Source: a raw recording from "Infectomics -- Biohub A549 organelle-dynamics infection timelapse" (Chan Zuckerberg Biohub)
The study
Live A549 human lung adenocarcinoma cells carrying a fluorescent organelle reporter and a viral-infection sensor were imaged in 3D over time on Mantis, a combined label-free and light-sheet microscope. With this marker, uninfected control (well A2) and Zika virus (well B2) were filmed, 9 fields each.

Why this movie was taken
It is one of many fields collected to follow organelles during infection; nobody chose it for what it shows. Cells received Zika virus at MOI 5. Top panel: fluorescence, green = TOMM20 (mitochondria), magenta = mCherry infection sensor. From general knowledge, not the record, such sensors are anchored in the endoplasmic reticulum and move into the nucleus once the viral protease cuts them. Bottom panel: label-free phase of the same field, one plane. 55 frames, 30 min apart, 3 to 30 h after infection (taking the archive's 'hours post perturbation' as the first frame); 0.186 µm per pixel. Fluorescence is a projection that may not span the whole cell depth, shown at fixed contrast with gamma 0.7; bright parts can saturate. Bleaching, drift and focus are uncorrected. Fields of one well can overlap.

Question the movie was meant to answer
Do the sensor signal, the mitochondria and cell shape change over this period, and if so when and in which cells?

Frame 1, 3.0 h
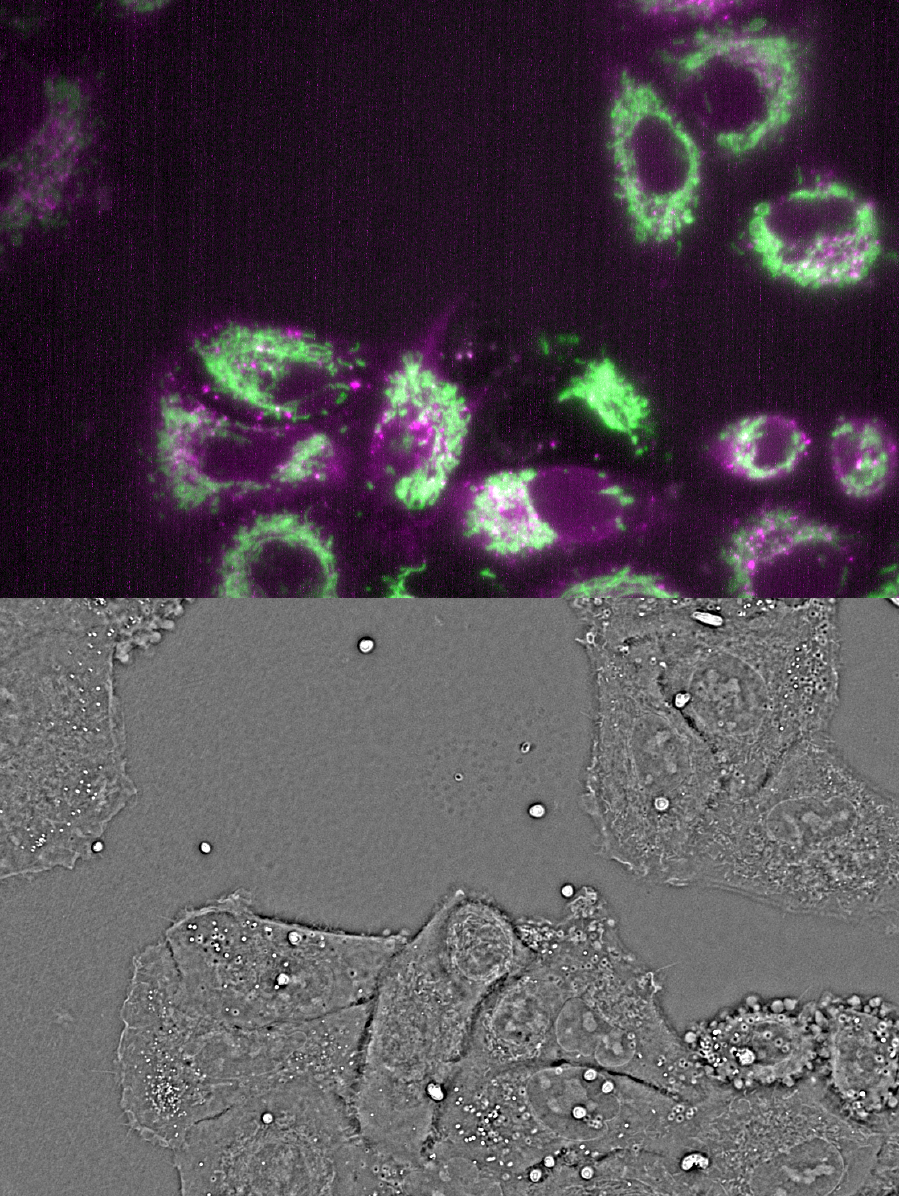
These A549 lung epithelial cells have met Zika virus at about five infectious units per cell, so most have probably taken up virus, but at 3 h they still look largely like cells at baseline. In flaviviruses generally, the incoming RNA is translated at the ER into a polyprotein that the viral NS2B-NS3 protease helps cut, and replication then remodels ER membranes. If the sensor works as presumed, that protease frees mCherry to enter the nucleus, so nuclear gain would report viral translation rather than entry.

Most cells are spread in flat islands with nucleoli visible in phase, and their TOMM20-labelled mitochondria form dense networks around the nucleus. The sensor is mostly faint and cytoplasmic, with puncta that may be mCherry persisting in lysosomes. No nucleus clearly outshines its cytoplasm. One cell in the lower island has diffuse signal across its nuclear region, with mitochondria massed on one side; high expression or leaky sensor could explain this as well as early cleavage.

Cells differ before any response: a neighbour with a compact, bright mitochondrial cluster has almost no sensor, so it may be unable to report infection. Two small, contracted cells already bleb at their edges, probably too early to blame on viral replication.

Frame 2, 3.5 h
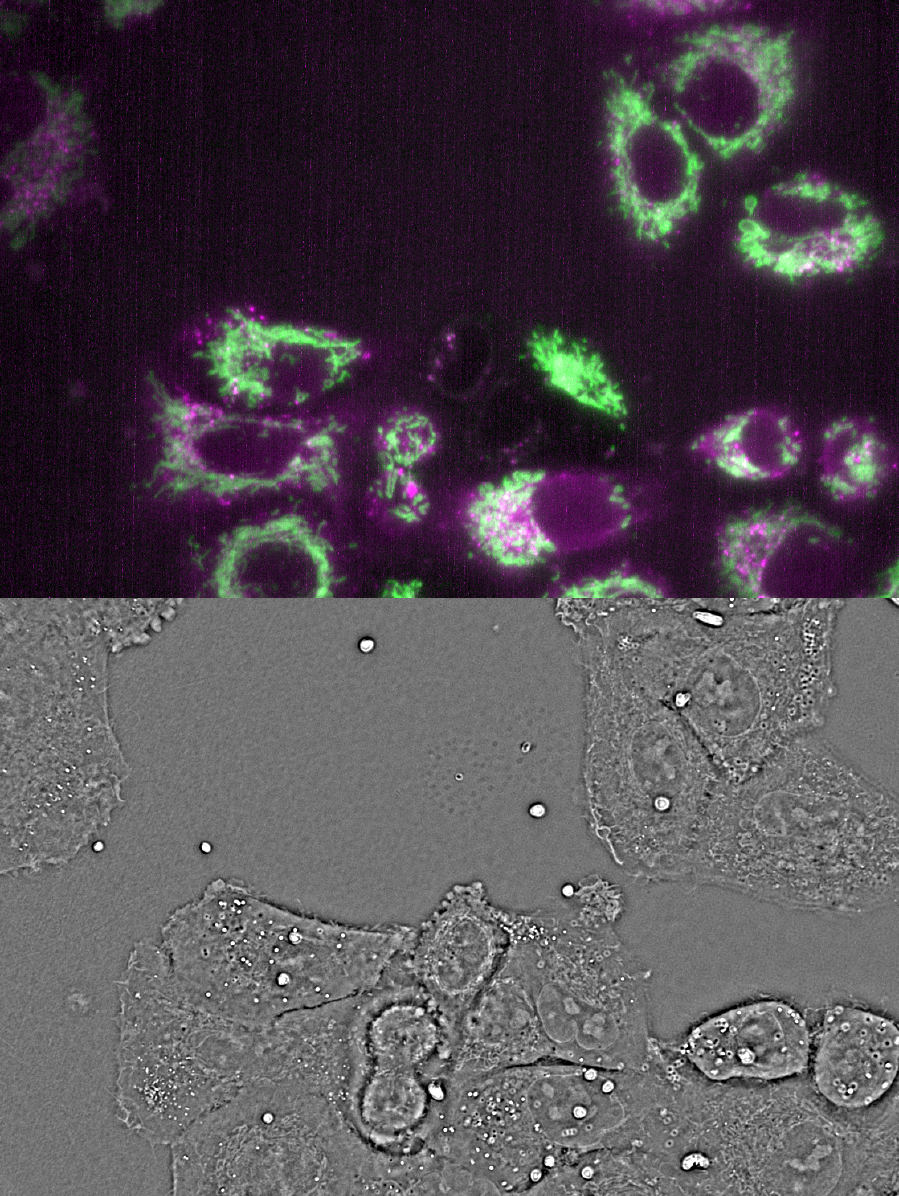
One cell in the lower island has divided, so the host cell cycle is still running this early after virus addition. At 3.0 h it was flat; now phase shows two rounded bodies joined at a narrow waist, with TOMM20-labelled mitochondria shared between them, which fits late cytokinesis. Its mitochondria have become short, separate rods. In mitosis generally, CDK1 signalling activates Drp1-driven fission, which helps both daughters inherit mitochondria, so this fragmentation is probably mitotic rather than viral. The bright sensor patch in the lower daughter need not mean cleavage either, since rounding concentrates signal and the nuclear envelope opens in mitosis.

The two small blebbing cells have lost most of their blebs and kept their mitochondria, so the blebbing was reversible and not evidence of death; as a similar-sized pair, they may be recently divided sisters.

Elsewhere no nucleus clearly gains sensor signal, and the cell with diffuse nuclear-region signal is little changed, favouring a pre-existing expression difference over rapid cleavage.

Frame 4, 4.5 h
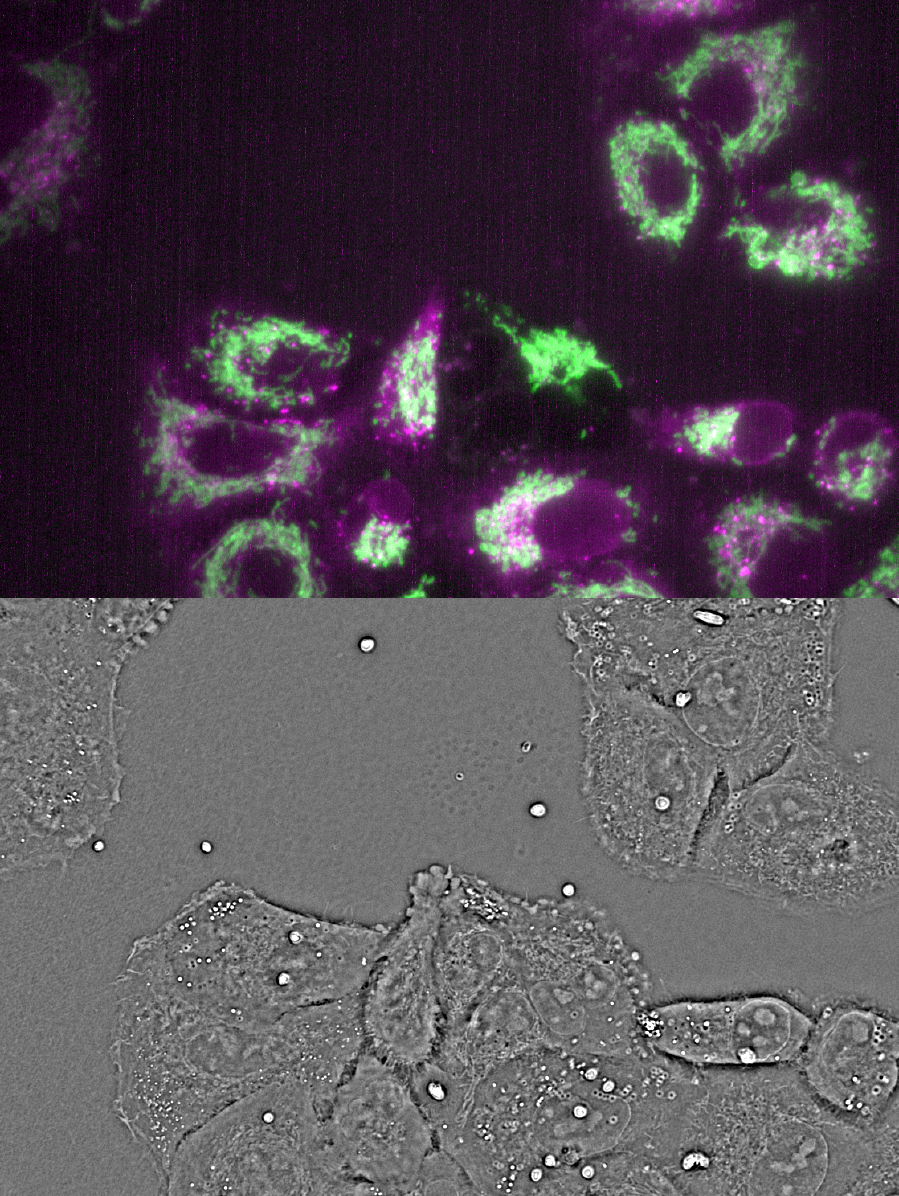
The dividing cell has finished separating and its daughters are returning to interphase shape. By 4.0 h they are already two tapered bodies; by 4.5 h the upper one is drawn out between its neighbours and the lower one is flattening. Their scattered TOMM20-labelled rods have gathered into dense clusters, along the cell's length in the upper daughter and beside the nucleus in the lower. This quick recovery supports mitotic rather than viral fragmentation. The lower daughter's bright sensor patch is gone, but diffuse sensor now covers its probable nucleus. Soluble mCherry caught as the nuclear envelope re-formed could explain that, so it is weak evidence for cleavage.

One of the small contracted cells has elongated, its mitochondria packed at one side of a nucleus with diffuse sensor. Its shape and thickness are changing too, so it needs following. The long-standing diffuse cell is steady, and most flat cells keep dark nuclei.

In the upper island, neighbours have pulled apart along a shared border, probably ordinary motility.

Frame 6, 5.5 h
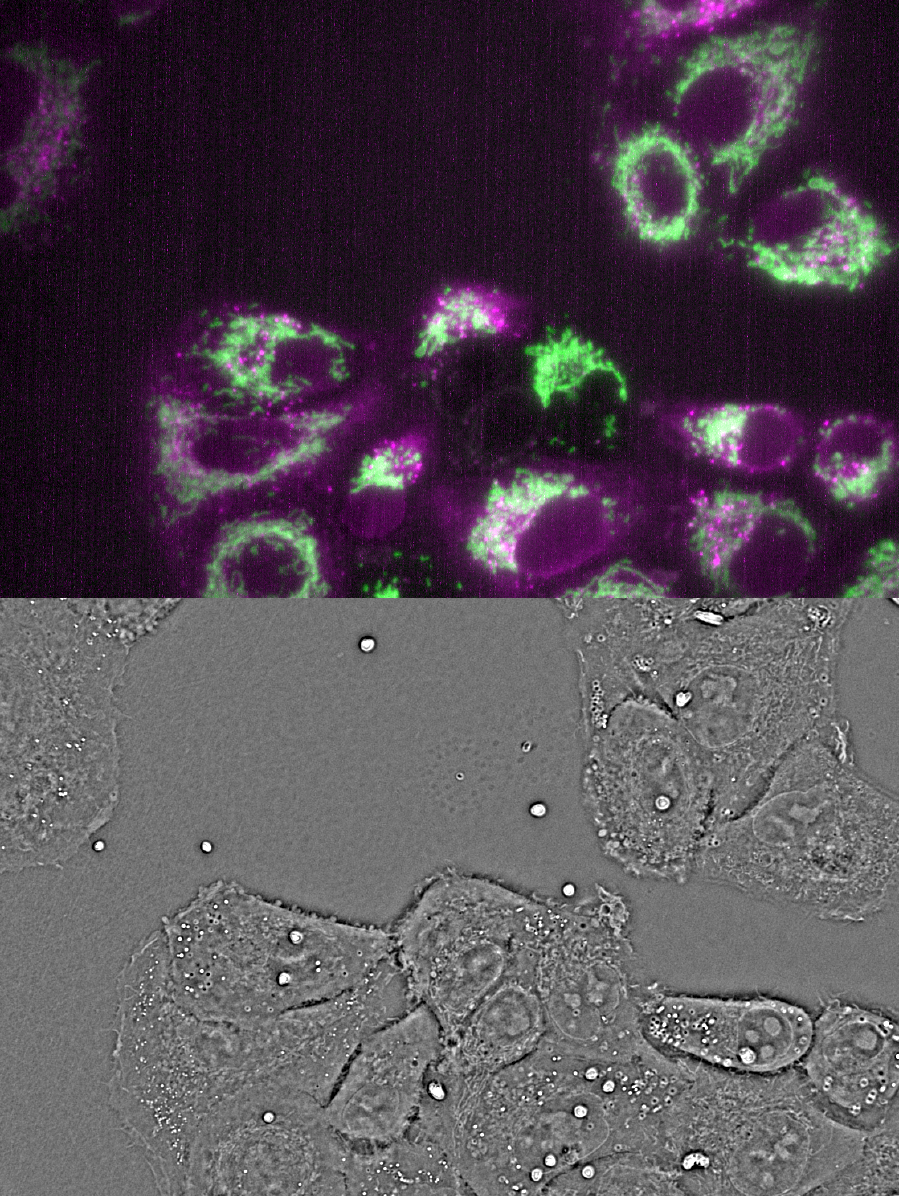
The two new daughters are re-establishing interphase polarity and moving apart, so division has led into normal spreading. The upper daughter leaves its narrow slot and spreads at the island's free edge by 5.5 h, with its TOMM20-labelled mitochondria collected beside that edge. The lower daughter's mitochondrial cluster swings from below its nucleus, around one side, to above it within an hour. This probably reflects nuclear rotation or repositioning of the centrosome and its microtubules, which carry mitochondria. Its nucleus still holds diffuse sensor; retained mitotic mCherry remains at least as likely as cleavage.

The sensor-poor cell draws in its long mitochondrial extension, then spreads mitochondria around its nucleus, so the network is being rearranged without collapsing.

In the upper island the gap has largely closed, supporting reversible motility. Two nuclei there look slightly more sensor-filled, but the change is small and could come from focus or cell thickness. The other diffuse nuclei are steady, leaving no convincing protease response yet.

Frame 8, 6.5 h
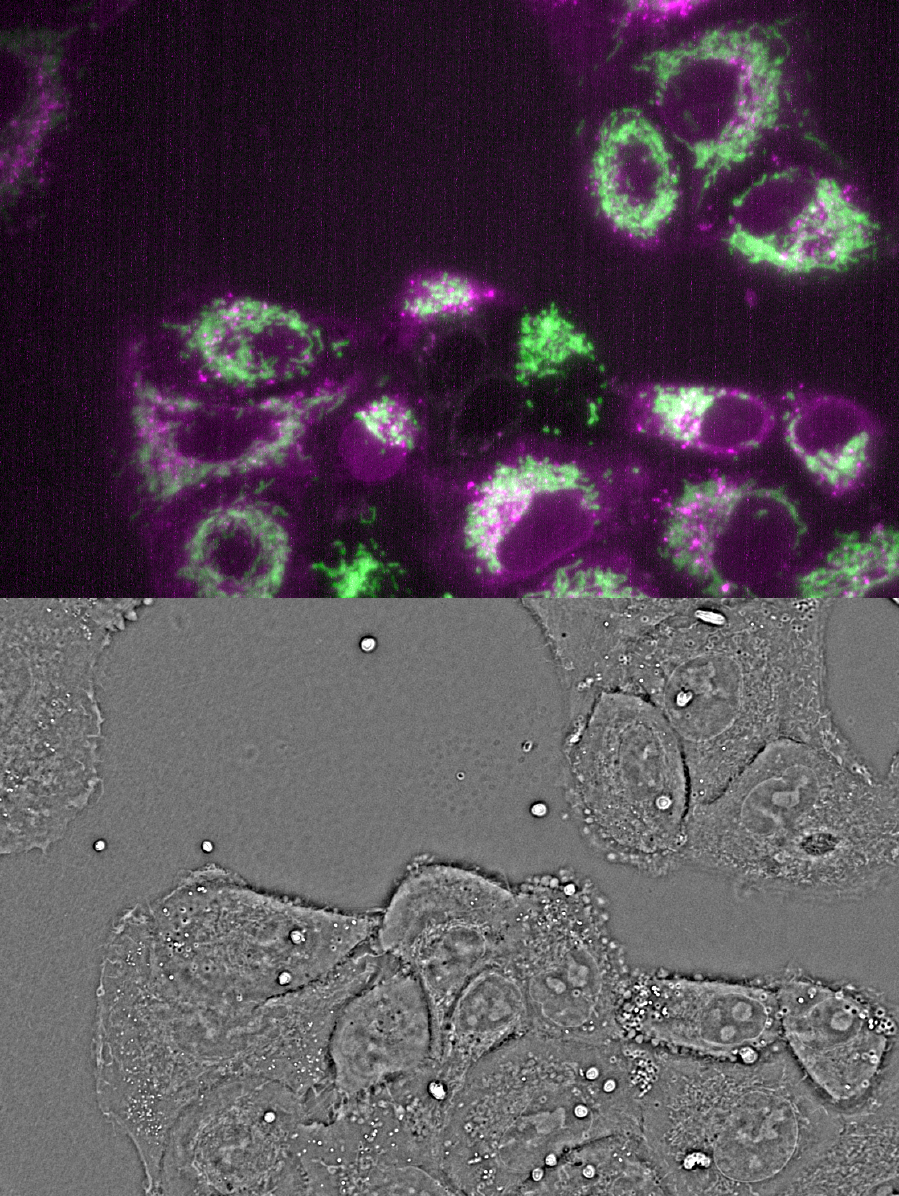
The new daughters are still remodelling rather than settling into a stable shape. The upper one stretches along the island's free edge by 6.0 h, then draws back into a compact dome by 6.5 h with its TOMM20-labelled mitochondria regathered, which fits cycles of protrusion and contraction. The lower daughter shortens and rounds while its nuclear sensor signal rises modestly over both steps. That could be early cleavage or continued import of soluble mCherry, but a thicker cell would also look brighter, so it remains a candidate only.

The sensor-poor cell wraps mitochondria around its nucleus at 6.0 h, but by 6.5 h that arc has become separate pieces. Fission or retraction could do this, and without sensor it cannot be tied to infection. Its margin and one of the small contracted cells' margins are now beaded, perhaps with blebs or retraction remnants.

Between these cells, two nuclei visible in phase lie in cytoplasm with almost no reporter, so infection there would go unseen. The long-standing diffuse cell and upper-island nuclei are essentially steady.

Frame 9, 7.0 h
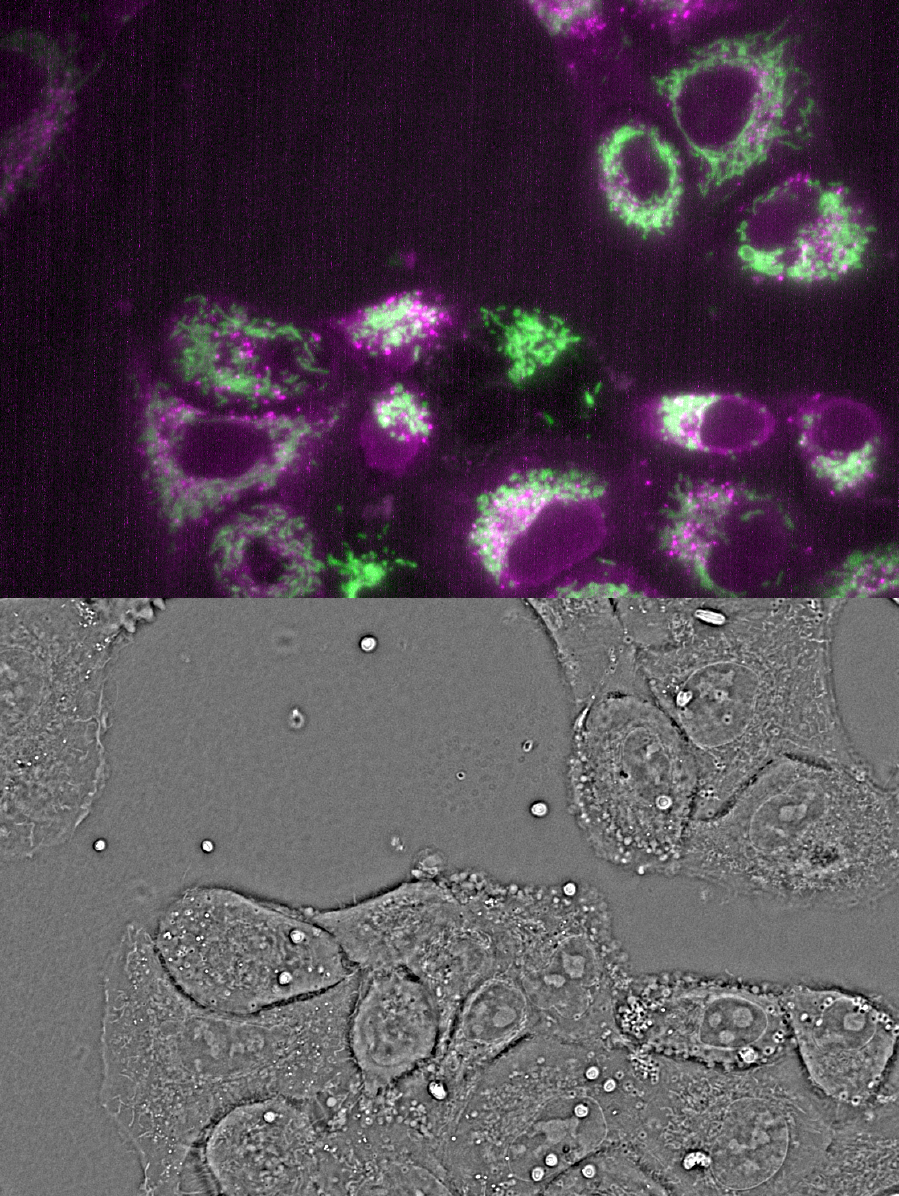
The new daughters are still changing shape, but neither gives a stronger infection signal. The upper one relaxes from its compact dome and spreads along the free edge toward its left neighbour, its TOMM20-labelled mitochondria fanning out among sensor puncta. The lower one narrows while its nuclear sensor stays level or dims slightly. Its earlier rise did not continue, which weakens the case for cleavage and favours changing thickness.

The sensor-poor cell has only a few detached mitochondria left around its nucleus, and its main cluster is a compact tubular mesh, so the earlier break-up did not become network-wide fragmentation. At the island's left side, a previously flat cell contracts into a sharply edged oval as sensor puncta gather near its nucleus. This could be the start of mitotic rounding or simple contraction; the next frames should tell.

In the long-standing diffuse cell, and in the lower daughter, mitochondria look rounder and more granular, some almost ring-like. Swelling or fission could do this, but so could focus. The diffuse cell's nuclear sensor is unchanged, so this is not yet linked to infection.

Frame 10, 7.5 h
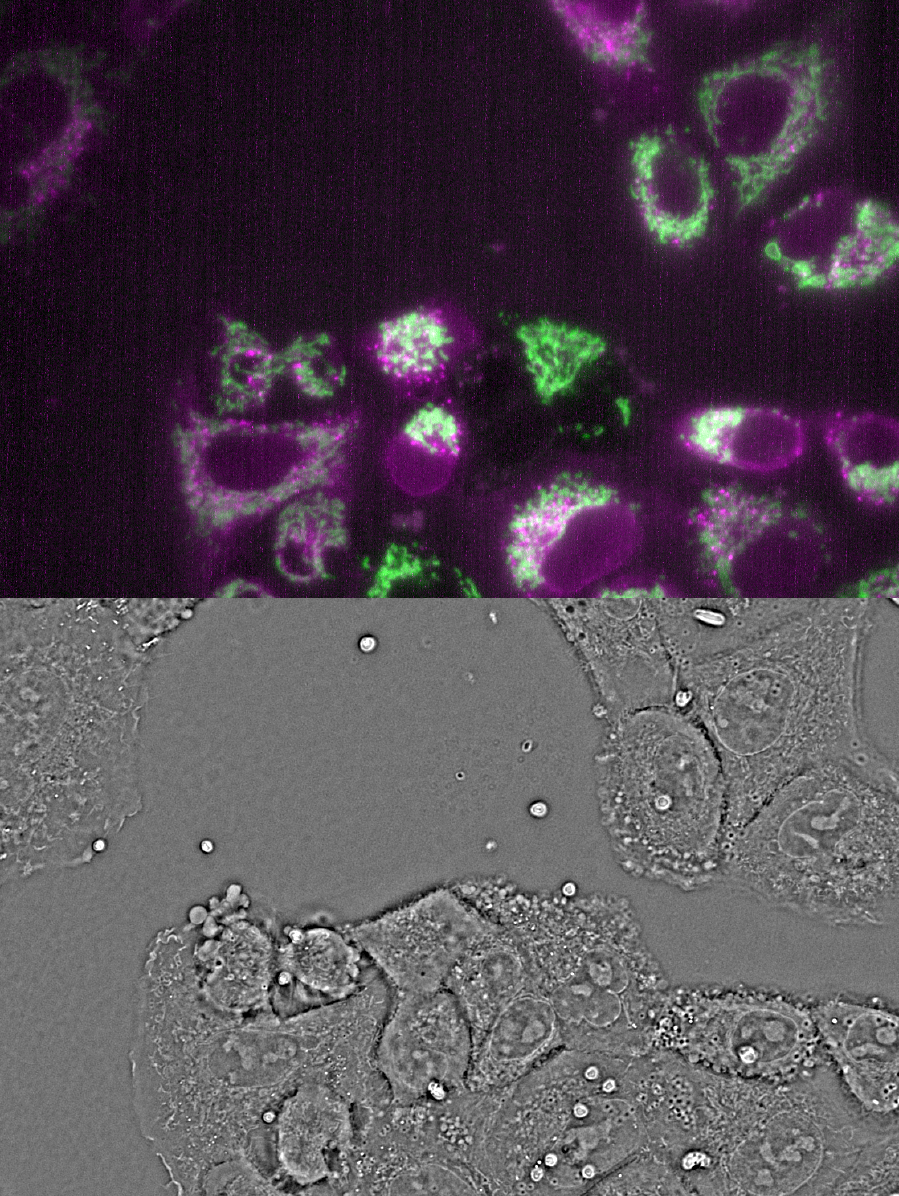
A second cell has divided: the left-side cell that contracted at 7.0 h is now two rounded bodies joined at a narrow waist, as in cytokinesis, so that contraction was probably mitotic rounding. TOMM20-labelled mitochondria lie in both halves and reach toward the bridge. Blebs crowd the outer pole of one daughter; in other dividing cells, polar blebs release cortical pressure as the furrow tightens, so they need not mean death. Neither daughter shows a strong sensor rise. Virus exposure has still not stopped cells cycling by 7.5 h.

Nearby, a lower-left cell has narrowed to a ruffled, sharp-edged body and its mitochondrial ring has become lopsided. It may be contracting or rounding up, and deserves following.

Of the earlier daughters, the upper gathers its mitochondria into a round cluster, while the lower's sensor-filled nucleus looks rounder but not clearly brighter. The long-standing diffuse cell is steady, so no convincing protease response has appeared.

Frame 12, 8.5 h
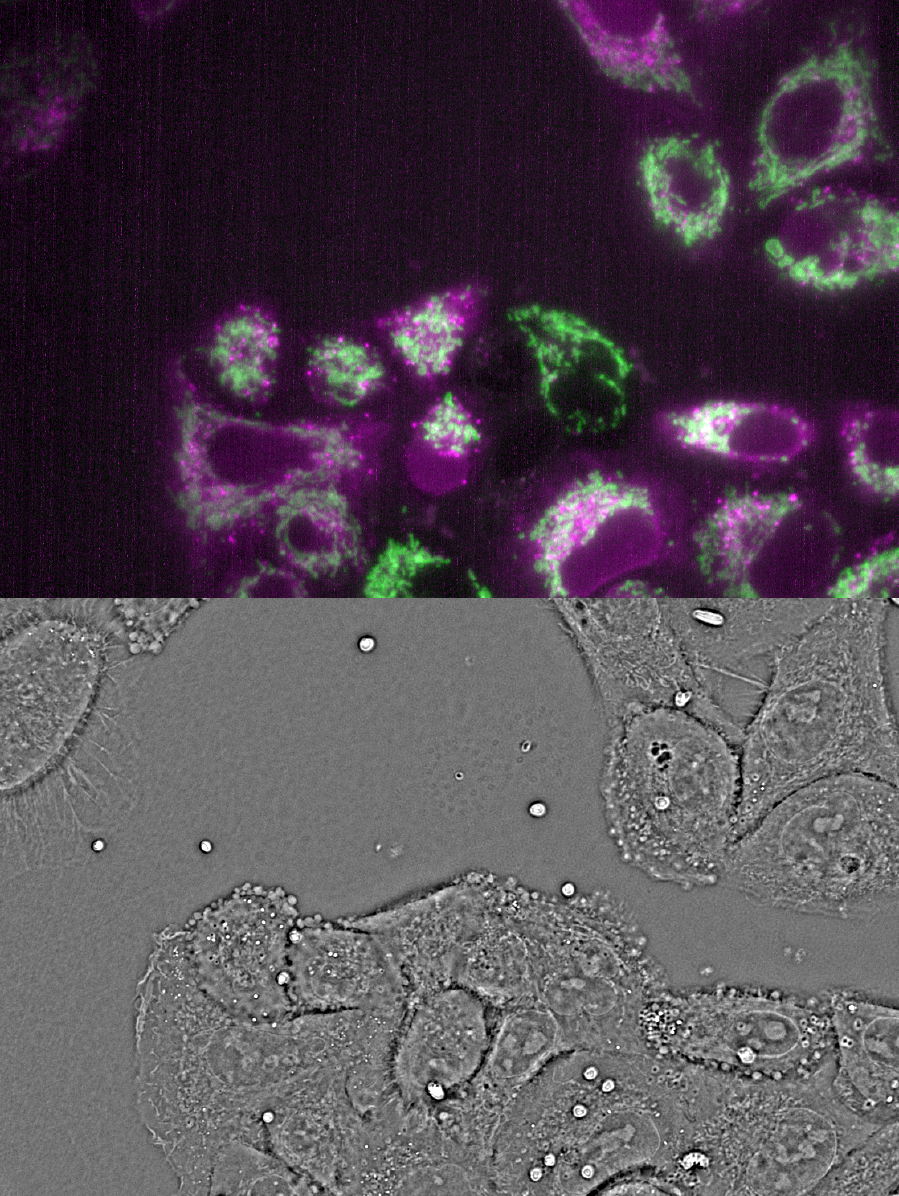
The newest division has finished and its daughters are re-entering interphase: by 8.0 h the bridge is no longer evident, and by 8.5 h both have flattened, the large polar blebs have given way to a finely beaded margin, and TOMM20-labelled mitochondria have gathered into compact clusters. That recovery supports blebbing tied to cytokinesis rather than death.

Another cell may now be entering mitosis. The large flat cell at the upper left, still spread at 8.0 h, contracts within 30 min into a sharp-edged dome, leaving long retraction fibres on the substrate. Its mitochondria blur as the cell body rises and the dark nuclear area disappears. Mitotic rounding fits best, but detachment remains possible until it divides.

The narrowed lower-left cell instead re-spreads with its mitochondrial ring restored, so its contraction was reversible. The sensor-poor cell extends its mesh into long tubules around the nucleus, strengthening the case against lasting fragmentation.

In the upper island, an oval cell shows a small cluster of dark, vacuole-like bodies beside its nucleus. It had similar ones at 6.0 h and none at 8.0 h, so they come and go. The long-standing diffuse nucleus is about a quarter brighter than during the first hours, a gain still small enough for thickness or focus to explain.

